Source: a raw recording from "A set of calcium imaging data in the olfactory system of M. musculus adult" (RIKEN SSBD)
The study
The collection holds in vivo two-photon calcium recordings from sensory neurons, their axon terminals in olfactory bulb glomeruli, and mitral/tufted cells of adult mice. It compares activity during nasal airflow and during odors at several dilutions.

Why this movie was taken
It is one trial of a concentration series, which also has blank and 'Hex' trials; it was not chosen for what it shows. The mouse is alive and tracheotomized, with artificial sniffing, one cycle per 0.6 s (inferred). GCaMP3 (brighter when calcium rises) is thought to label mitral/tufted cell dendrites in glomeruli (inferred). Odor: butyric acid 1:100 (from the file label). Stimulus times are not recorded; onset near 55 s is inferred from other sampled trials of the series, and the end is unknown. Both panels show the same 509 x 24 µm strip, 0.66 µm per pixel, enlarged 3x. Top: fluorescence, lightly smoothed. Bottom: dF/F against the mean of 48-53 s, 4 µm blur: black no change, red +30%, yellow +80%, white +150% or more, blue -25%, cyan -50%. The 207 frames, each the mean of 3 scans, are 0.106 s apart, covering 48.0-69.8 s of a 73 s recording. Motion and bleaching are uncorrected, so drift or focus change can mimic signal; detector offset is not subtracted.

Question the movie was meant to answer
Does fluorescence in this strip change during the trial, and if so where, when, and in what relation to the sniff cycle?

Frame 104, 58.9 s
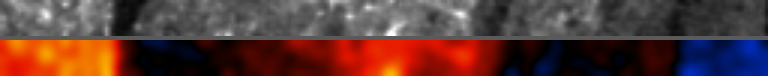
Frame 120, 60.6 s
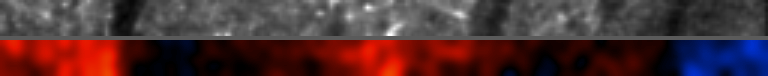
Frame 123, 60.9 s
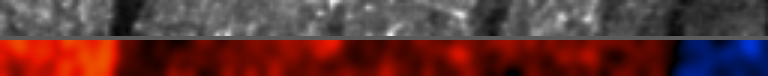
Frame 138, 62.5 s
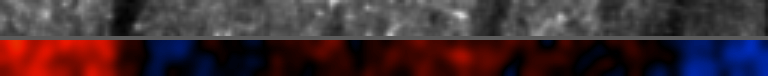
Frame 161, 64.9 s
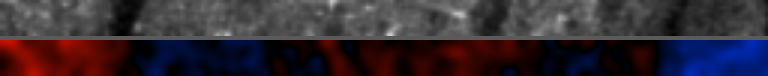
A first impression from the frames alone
Odor leaves the core on its old sniff phase and moves its neighbours to nearly opposite phase. Seen in this movie: before odor, core and neighbours pulse within about 0.1 s of each other. From about 58.9 s the core dips when its neighbours rise (59.7, 60.3 and 60.9 s), and a small out-of-step ripple remains after odor. Measured shifts were about 0.15-0.3 s, with none in the blank. Inference: active glomeruli may impose sniff-paced inhibition on neighbours so that these can fire only in the complementary half-cycle, or odor may retime their sensory input. The result would be a phase code in weakly driven glomeruli whose mean level hardly changes.

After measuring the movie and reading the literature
Butyric acid retimes sniff-locked pulses around one glomerulus
In the one butyric acid trial available, the sniff-paced calcium pulses on both sides of a central glomerulus moved by about a third of a cycle relative to it, and most kept the new timing after the centre's odor response had faded; the cause is untested.

What is missing comes first: one butyric acid trial, no repeat, no sniff trace, no sensory-terminal recording and no inhibition test. The timing change is seen; its cause is not.

Before odor, every glomerulus in the strip pulses once per artificial sniff, at 1.67 Hz, with small fixed offsets. After butyric acid, all 19 of 19 rhythmic blocks outside the core change their lag to it by more than 0.08 s; two blocks in F lose their rhythm. The blank gives 0 of 21, and three Hex trials give 0 of 57 during odor and 1 of 63 after. At core troughs, neighbours sit above their own mean in 0-1 of 10 sniffs before odor and in 9-10 of 11 at 58-65 s.

The first reader therefore saw something real, with corrections. The final lag is 110-145 degrees, not half a cycle. The core itself advances by 0.06-0.07 s, and only its left part clearly keeps near its old timing. The change is complete about one second after onset, not near 58.9 s. Region A, the most strongly excited, changes too, then drifts back late.

Processing is an unlikely author: identical averaging, smoothing and compression yield no such shift in four other movies. Lateral sniff-locked motion is at most 0.05 pixel, core subtraction does not undo the shift, and bright-minus-dark pixels, which cancel haze, show the same phases. Axial motion is unmeasured.

One added sniff-locked component, with trough at 0.01-0.06 s, describes the change in A, B, D, E and F. I infer sniff-paced suppression or retimed input, but new excitation at the opposite phase would look the same. The data speak against the core as the cause. A is excited yet shifts; B, D and E keep the new timing when core mean is back at 1.02x; and Hex100 raises the core equally without a phase shift in A or F. Also awkward, the D/E rhythm was already weak before odor in this trial. Reduced sensory input is at least as good an origin as bulbar inhibition (PMC8059884).

The nearest paper opened, PMC3432043, proposes opposite respiratory patterns in neighbouring units through lateral inhibition. PMC7378796 reports odor phase advance in mitral but not tufted cells. By title and memory, odor-evoked phase shift is the main claim of the likely source, Iwata et al. 2017, which I could not open. What remains is one imaged example of the switch across adjacent glomeruli, and its persistence. Repeat trials with sniff pressure, and the same odor imaged in sensory terminals, would decide.

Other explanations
1. Odor suppression or retiming of sensory input (about 30%, one route to the best explanation). For: outlasts odor; F mean stays low (0.71x); PMC8059884 finds M/T suppression nearly always matched in glutamate input. Against: untested here.
2. Bulbar lateral inhibition from any active glomeruli, including outside the strip (about 25%, other route). For: change trough follows the odor-period core peak by about 0.1 s. Against: persistence; Hex core activation does not reproduce it.
3. Sniff-clock slip (about 10% for part of the absolute shift). Cannot change relative phase; cannot be checked without a sniff record. Hex trials show none.
4. Motion, focus, haze (about 5%). Lateral locked motion <=0.05 px. Bright-minus-dark pixels within each region, which cancel smooth haze, show the same phases: odor A 0.35, B 0.33-0.34, D 0.38, E 0.35, left core 0.58 s (E only s/n 3). Z motion not measurable.
5. Another rhythm, or heartbeat aliased by 0.106 s frames (<3%): best frequencies by epoch in neighbours B, D and E stay at 1.665-1.68 Hz, before and after; A reads 1.64 and core 1.65 Hz in single epochs. A 7.8 Hz rhythm could alias here but would have to stay at that value, and 3-scan averaging would weaken it (inference).
6. Trial state: an abnormal D/E baseline before odor may contribute; not separable with one trial.

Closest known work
Nearest opened: PMC3432043 (passages). Its interpretation proposes that a strongly respiration-driven glomerulus, via granule cells, inhibits M/T cells of neighbouring glomeruli, giving negative slow oscillations and suppressive synchronized discharge. Same: opposite respiratory patterns in neighbouring units. Differs: rat intracellular recordings and a proposed scheme, not imaged side by side, no odor-triggered switch in the passages read. Left as new: one imaged example of the switch across adjacent glomeruli and its persistence.
PMC7378796 (opened): odor advances putative mitral spikes (269 to 207 ms) while tufted cells keep baseline timing; similar size to the core advance, but a cell-type contrast and no inversion.
PMC8059884 (passages): M/T suppression almost always accompanied by suppressed glutamate input; favours a sensory origin.
PMC6597857 (passages): artificial inhalation; feedforward inhibition may delay M/T responses; no neighbour inversion in passages read.
PMC3610170, PMC12236928: searched inside for phase terms, no matches.
Iwata 2017 (no PMC id, NOT opened): presumed source; odor-evoked phase shifts.

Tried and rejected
Rejected as full explanations: lateral motion and drift; core light in neighbours (10-50% subtraction); smooth haze (bright-minus-dark pixels); duplicated frames and saturation; a second rhythm (best frequency per epoch); filter-only effect (cubic-trend sinusoid fits and high-passed single-sniff counts agree); phase wander (blank, same fits). Processing: top-panel grey values were gamma-inverted approximately and come from lightly smoothed 8-bit, compressed video; 3-scan averaging gives 5.7 frames per sniff, enough for 1.67 Hz phase but not waveform detail, and the same processing gives no shift in the other four movies. The strip is 24 um of each glomerulus, so whole-glomerulus timing is unknown. Two Hex drift registrations jumped and were discarded.

